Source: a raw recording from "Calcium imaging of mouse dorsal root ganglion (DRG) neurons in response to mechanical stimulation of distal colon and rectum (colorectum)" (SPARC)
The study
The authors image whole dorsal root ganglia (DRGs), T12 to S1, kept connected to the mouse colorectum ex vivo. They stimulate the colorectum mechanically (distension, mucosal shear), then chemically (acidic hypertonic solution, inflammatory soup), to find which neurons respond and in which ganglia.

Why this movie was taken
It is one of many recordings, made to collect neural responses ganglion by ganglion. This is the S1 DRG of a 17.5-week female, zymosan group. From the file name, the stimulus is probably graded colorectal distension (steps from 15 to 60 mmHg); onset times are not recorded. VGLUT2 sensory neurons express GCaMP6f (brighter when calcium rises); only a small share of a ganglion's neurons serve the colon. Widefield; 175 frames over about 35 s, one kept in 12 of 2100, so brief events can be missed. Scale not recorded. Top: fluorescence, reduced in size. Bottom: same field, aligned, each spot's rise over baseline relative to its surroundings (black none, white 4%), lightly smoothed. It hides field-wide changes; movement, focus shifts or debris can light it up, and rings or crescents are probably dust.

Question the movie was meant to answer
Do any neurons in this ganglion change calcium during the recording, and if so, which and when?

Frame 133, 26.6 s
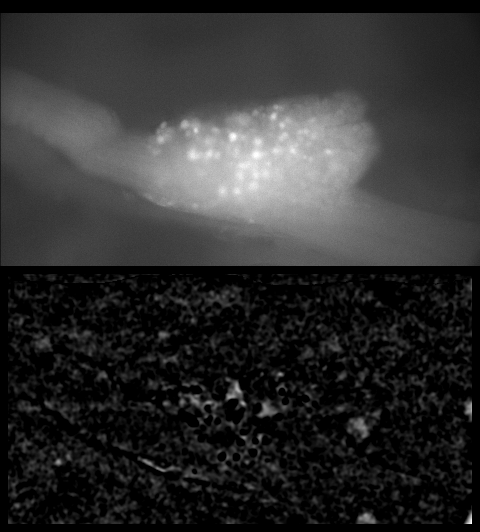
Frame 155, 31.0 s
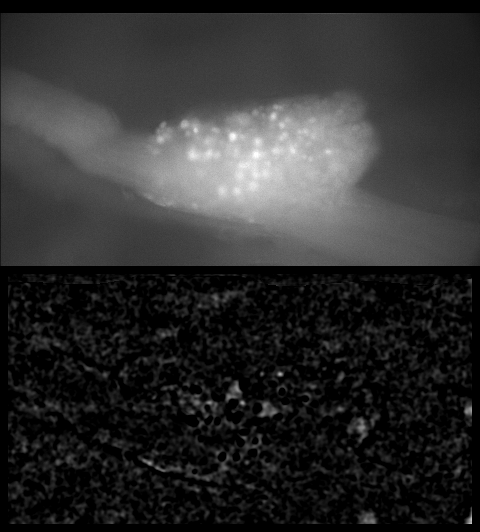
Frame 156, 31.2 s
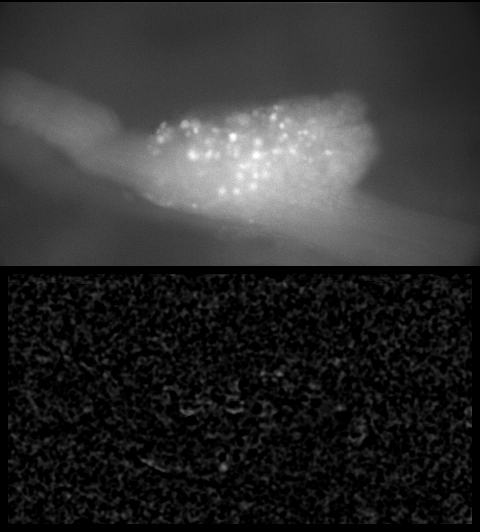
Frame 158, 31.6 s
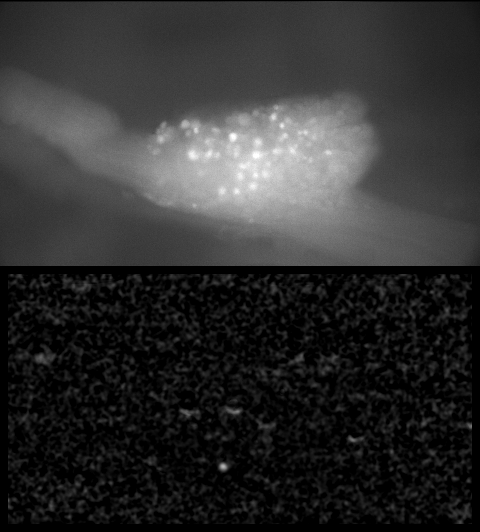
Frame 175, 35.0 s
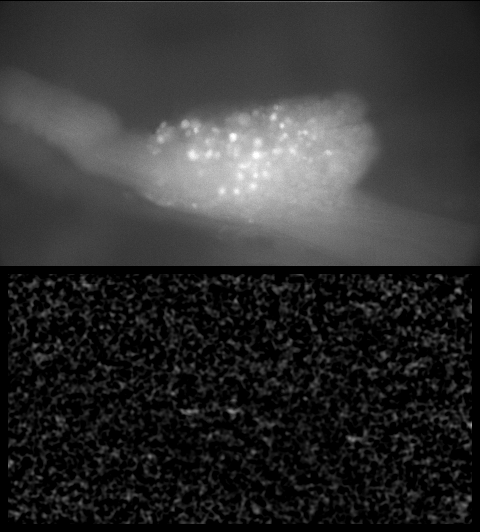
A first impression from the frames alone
Repeated bursting outlasts the largest displacement and is strongest after it ends. Seen: the soma signal fluctuates from about 28 s during the fourth hold, is strongest at 31.6 s after the ganglion has returned, dips at 32.0 to 32.2 s, recovers at 32.4 to 32.6 s, falls by 33.4 s, peaks again at 34.0 to 34.2 s and is gone by 35.0 s. Crescents elsewhere stay nearly constant. Inference: GCaMP6f clearance in the other responder took about a second, so these re-rises need renewed spikes and are not one slow decay. The result could be an after-discharge following strong distension, a response to colon contraction after emptying, or unrelated bursting. After-discharge would be a useful sensitised phenotype in a zymosan-group mouse.

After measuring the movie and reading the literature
Sensory neuron's irregular firing starts before colon stretch
In one recording, one sensory neuron really does flicker on and off after the last stretch of the colon ends, but it seems to have started just before that stretch visibly moved the tissue and did not do it in a second trial, so an after-effect of strong stretch is not shown.

First, what could not be tested. There is no pressure trace, no wall motion, no full-rate data and no repeat of this protocol at this focus. The cause of the firing is therefore open, and everything below rests on one neuron in one trial.

In that trial the neuron does what the first reader saw after the last displacement: calcium peaks at about 31.5 s, dips, rises again near 32.5 s, falls, and rises once more near 34 s, in still tissue. It is the most variable of 30,814 ganglion pixels then. Without choosing windows by eye, 0 of 849 spaced control sites have second or third peaks as large. A spike transient lasts about 1.3 s in these neurons, so the re-rises imply new spikes. They could be single spikes; bursts are not shown. Keeping one frame in 12 is unlikely to create peaks this slow.

'Outlasts the largest displacement' is true, but as an after-discharge it is weak. The episode begins about 0.6 s before the fourth displacement (0 of 849 controls, by a modest margin, 0.62 against a maximum of 0.51). 'Strongest after it ends' is not supported (z=0.5). The still interval after the third step is silent, and so is a second distension trial at another focus, where this signal should still have been detected. The other responder starts about 13 frames before any displacement.

Some measurements go the other way. The neuron's earlier episodes fall late in the second hold and at the end of the first, so all three touch a distension. It is silent through the resting period before the first step and in both shear recordings. Its silence in the third hold is less telling than it looks, because a sustained response below about 0.7 would be missed there.

A zymosan phenotype cannot be judged from one cell. In one saline-mouse L6 ganglion other neurons fluctuate before the first step or rise after the last; the L6 ganglion of this mouse gave no convincing example.

My commitment: irregular episodic firing about 55%; drive from wall contraction about 22%; after-discharge about 20%; artefact about 3%. The nearest known result that I opened is irregular spontaneous firing of human rectal nerves, with silent spells. What is left as new is one mouse S1 soma doing something similar across the last step. I found no report of post-step firing in the parts of the source papers read; their figures could not be viewed. Interest is low until it is repeated with pressure recorded.

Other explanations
After-discharge or outlasting response of a distension-sensitive afferent (about 20%). For: all three episodes touch a hold and firing lasts about 3 s past the last step. Against: onset before the fourth displacement, no post-step activity at frames 123-127 after hold 3 (-0.07, controls +/-0.2), no repeat in Lyr2.
Drive from colon wall contraction, including after emptying (about 22%). For: irregular timing; muscular afferents respond to contraction. Against: wall not measured; no matching ganglion movement. Untested.
Motion, focus or dust artefact (about 3% for frames 157-175): tissue still, compact spot, 0 of 849 controls. Within the hold (131-155) artefact is a serious concern, control spread about +/-1.
One slow GCaMP decay: contradicted by the two re-rises.
Zymosan sensitisation: not testable with one mouse and one cell. In 1 saline-mouse L6 ganglion, other neurons fluctuate before the first step or rise after the last, so such patterns are not specific to zymosan.

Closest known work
Nearest in kind: PMC5298880 (opened at passages): human rectal nerves fire irregularly and spontaneously in 24 of 28, with occasional silent spells up to 30 s. Same: irregular, intermittent activity of a rectal sensory pathway. Differs: human nerve trunks, multi-unit, no distension steps. Left as new: only that one mouse S1 soma, imaged with GCaMP6f, shows such an episode across and after the last step of one trial.
PMC7991386 (opened in part): same group, preparation and steps; no post-step analysis in the parts read.
PMC6513768 (opened in part): L5-S1 version; S1 cells are 8.3% of responders. My keyword search there failed on all terms, so it is no negative.
PMC3791392 (opened at passages): mouse colon spinal endings show ongoing calcium discharge under maintained stretch; endings, no after-effect in the passages read.
PMC5739434 (opened at passages): rat bladder afferent firing related to transient contractions.
PMC12140901 (abstract only): clustered DRG firing from vascular motion after nerve injury.

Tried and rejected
Disc-minus-ring traces were too noisy (soma late sd 0.84; control 99th percentile 1.05). A transient map was dominated by bright somata during motion and did not rank this soma highly (0.69). I therefore used still periods.
Processing of the data: one frame in 12 kept (about 5 Hz). A spike transient of about 1.3 s spans about 6 kept frames, so subsampling is unlikely to create peaks 1.0-1.5 s apart, but spike counts cannot be recovered. The lower panel is smoothed in time and widens peaks, so I measured the raw top panel. Downsizing and widefield blur mix in neighbours, and another cell at the same spot cannot be excluded. Raw full-rate frames were not available.
Sensitivity of the negatives (final 18 frames; sd): adding this soma's own late signal at its site gives 0.30 in Lyr2 (scaled to 65% contrast; control 99% 0.22, max 0.24; seen 0.11), 0.39 in Lyr1 shear (0.22, 0.26; seen 0.18), 0.30 in Lyr2 shear (0.21, 0.29; seen 0.18). All detectable; none seen. The Lyr2 scaling assumes this soma blurs like its neighbours.
That Lyr2 is a separate trial is inferred from the same dust positions, slightly different timing and the missing responder.
L6 of the same mouse: no convincing post-step soma in a top-14 screen.

